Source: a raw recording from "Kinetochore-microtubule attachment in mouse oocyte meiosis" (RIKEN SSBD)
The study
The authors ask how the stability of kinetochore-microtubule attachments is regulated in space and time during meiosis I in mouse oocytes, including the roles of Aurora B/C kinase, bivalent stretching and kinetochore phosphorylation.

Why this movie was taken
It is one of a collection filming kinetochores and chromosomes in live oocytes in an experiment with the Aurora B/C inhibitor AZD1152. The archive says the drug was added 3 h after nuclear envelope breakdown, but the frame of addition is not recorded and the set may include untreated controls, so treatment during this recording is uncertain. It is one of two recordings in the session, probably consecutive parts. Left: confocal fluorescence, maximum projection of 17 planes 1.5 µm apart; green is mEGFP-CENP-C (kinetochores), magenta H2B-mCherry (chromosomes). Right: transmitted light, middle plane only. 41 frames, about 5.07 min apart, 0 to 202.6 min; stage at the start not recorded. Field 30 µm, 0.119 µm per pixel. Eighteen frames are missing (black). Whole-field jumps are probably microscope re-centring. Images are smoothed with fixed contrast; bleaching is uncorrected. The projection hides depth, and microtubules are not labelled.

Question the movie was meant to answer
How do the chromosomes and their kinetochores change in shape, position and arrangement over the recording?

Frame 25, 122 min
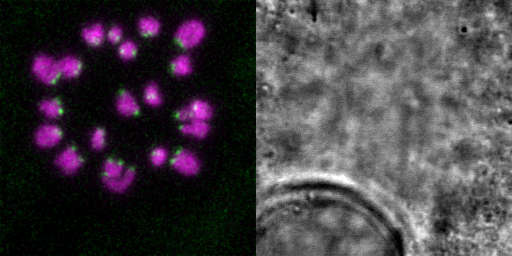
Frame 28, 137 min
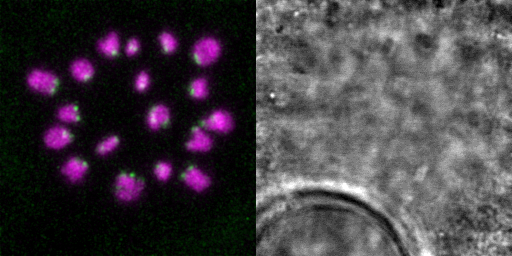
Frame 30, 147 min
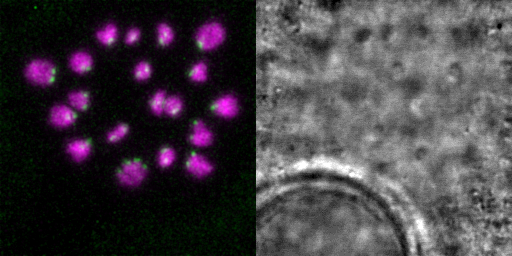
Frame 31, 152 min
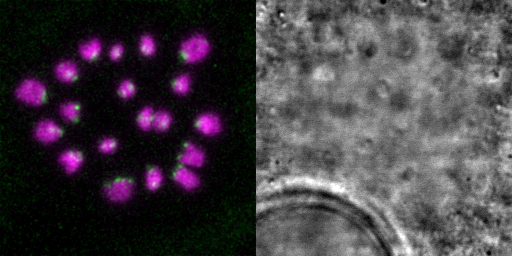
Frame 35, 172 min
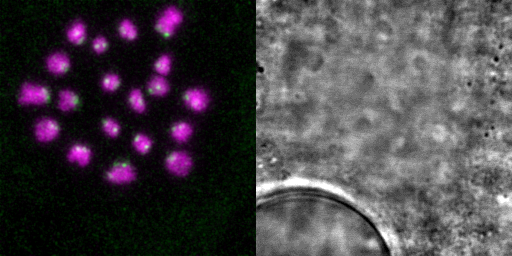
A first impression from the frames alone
One bivalent with opposed kinetochores pivots the same way for over an hour, against the ring's turn. By eye, this bivalent's long axis is steep at 122-127 min, about 35-40 degrees at 137-147, about 20 at 152, near horizontal at 162, then tilted the other way at 172-177 and steep again by 187. That adds up to roughly 120-140 degrees, mostly in one sense, while CENP-C foci stay near opposite ends. The ring turns slightly in the opposite sense over the same period, so rigid rotation of the whole mass cannot explain it. The notes describe separate pivots but not their sum. Inference: side-on kinetochores may walk around a local microtubule bundle, or the inner array may be reorganising its axis with this bivalent reporting it early. The pivot ends close to the later shared axis, so it may be a directed search rather than random tumbling. A 3D tilt could mimic part of it, and missing frames leave the 162-172 min step ambiguous.

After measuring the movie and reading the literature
One paired chromosome pivots before joining a shared axis
In one maturing mouse egg, one small paired chromosome inside the chromosome ring appeared to turn by about 150 degrees, mostly one way, in about an hour; its cause is untested, and one neighbour's centromere pair turned similarly, so this is most simply ordinary reorientation while the spindle forms.

First, what could not be tested: there is only a projection and no microtubule label, so neither the true 3D angle nor the cause was measured. The other movies gave no fair replicate (0 of 3).

In early meiosis I, mouse bivalents gather in a belt around a round microtubule mass before a bipolar spindle imposes one axis. One small inner bivalent was said to pivot in one sense for over an hour. In projection it does (1 of 1): its DNA axis turns 152° clockwise from 122 to 188 min, with two small reversals. Its CENP-C pair turns likewise. It keeps its size, and automatic linking follows it across the missing frames to 188 min. The ring turns only about 5-11° the other way, poorly measured. The foci are opposed from 132 min, not from the start.

Projection could have produced part of this. The K-K distance halves at 122 and 152 min, and the DNA looks rounder at 172-177 min, so the axis passes well out of plane.

The proposed meanings are not supported. The bivalent starts near its final axis, leaves and returns, which does not look like a directed search. Nor does it clearly lead the group. K axes of the bivalents followed are incoherent to 152 min, then reach 0.82 at 172 min and 0.98-0.99 at 177-188 min (n=6), and 6 of 6 turn together in the last interval. DNA axes disagree: coherence is already 0.66-0.80 early and 0.51-0.87 late, and only 3 of 6 turn clockwise in that interval. Many of those bodies are nearly round, but the alignment claim rests on K axes only.

The turn is not unique: by K axis, 2 of 3 inner bivalents turn clockwise by over 200° and 1 of 3 does not.

One result counts against a wholly ordinary reading. Simulated free rotational diffusion gives so large and steady a turn in only 0.1-1.8% of runs, or 0.9-12% as the best of seven. Something may bias the turn: alignment with the forming spindle, group rotation, tilt, or a local torque. These cannot be separated here.

The nearest opened paper, PMC6063951, already reports single bivalents rotating in mouse prometaphase I. What is left is the steady one-sense course of one bivalent in one oocyte. The source paper was not readable beyond its abstract. I take it as ordinary reorientation followed by group alignment, about 70% likely; 3D tracks with labelled microtubules in many oocytes would decide.

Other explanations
1. Pure random rotational wandering (about 20%, lowered after the new test). AGAINST: simulated isotropic 3D diffusion with the same frame gaps gives net >=152° with net/path >=0.85 in 0.1-1.8% of runs; best of 7, 0.9-12% depending on the assumed step size. FOR: post-hoc choice of bivalent; sign-flip p 0.02, 0.14 as best of 7.
2. Mainly tilt through the optical axis (about 35% for a large share). FOR: shortening at f25 and f31, rounder DNA at f35-36. AGAINST: K separation is 1.4 µm or more in most frames.
3. Rotation of the inner group or spindle (about 40% for 177-188 min; about 15% for all). FOR: 6 of 6 K axes turn together f36-38; upper inner K axis -242° net, net/path 0.95. AGAINST: lower-right goes +35° (K) or +63° (DNA) net; mixed DNA steps; early axes incoherent.
4. Walking round a local microtubule bundle, or directed search (about 12%). FOR: more persistent than diffusion. AGAINST: ends on its starting axis. Mechanism untestable without microtubules.
5. Identity swap (under 5%): a check linking and constant area argue against.

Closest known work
Nearest opened: PMC6063951. Live mouse oocytes at 2-6 h after nuclear envelope breakdown; driving bivalents rotate relative to the spindle (10 of 17 starting the unfavoured way round), Aurora-dependent; it cites Kitajima 2011 for frequent reorientations. Same: single bivalents rotating in prometaphase I. Differs: scored as flips of a marked asymmetric bivalent, not cumulative turning, in the passages read. Left as new: only the one-sense, roughly 150° projected course of one bivalent.
PMC12457643 (opened): prometaphase belt and inner/outer biorientation; no single-bivalent turning in passages read.
PMC4755749 (opened): human bivalents rotated 90° by split sister kinetochores; different species and event.
PMC5832872 (opened): prometaphase rosette, mitotic cells.
PMC7363986 (opened): summarises Yoshida 2015.
PMC7253481 (opened): search words matched only its reference list.
PMC6523234 (not opened; seen): rotational forces in the mitotic spindle.
Kitajima 2011 (Cell), probably closest, was not available.

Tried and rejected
Rigid ring rotation as cause: rejected. Identity swap: rejected by automatic linking. Target reporting the final axis early: not supported, since it began near that axis and K axes align as a group. Uniqueness: not upheld on K axes. My first coherence figures used three inner bivalents only; all followed bivalents are now used, which lowers 172 min from 0.97 to 0.82. My first estimate for random wandering (40%) was too high and is lowered by the diffusion simulation. The sign-flip test assumes independent steps. Automatic searches of L14 and L3 found no tracks and are uninformative, not evidence of absence.

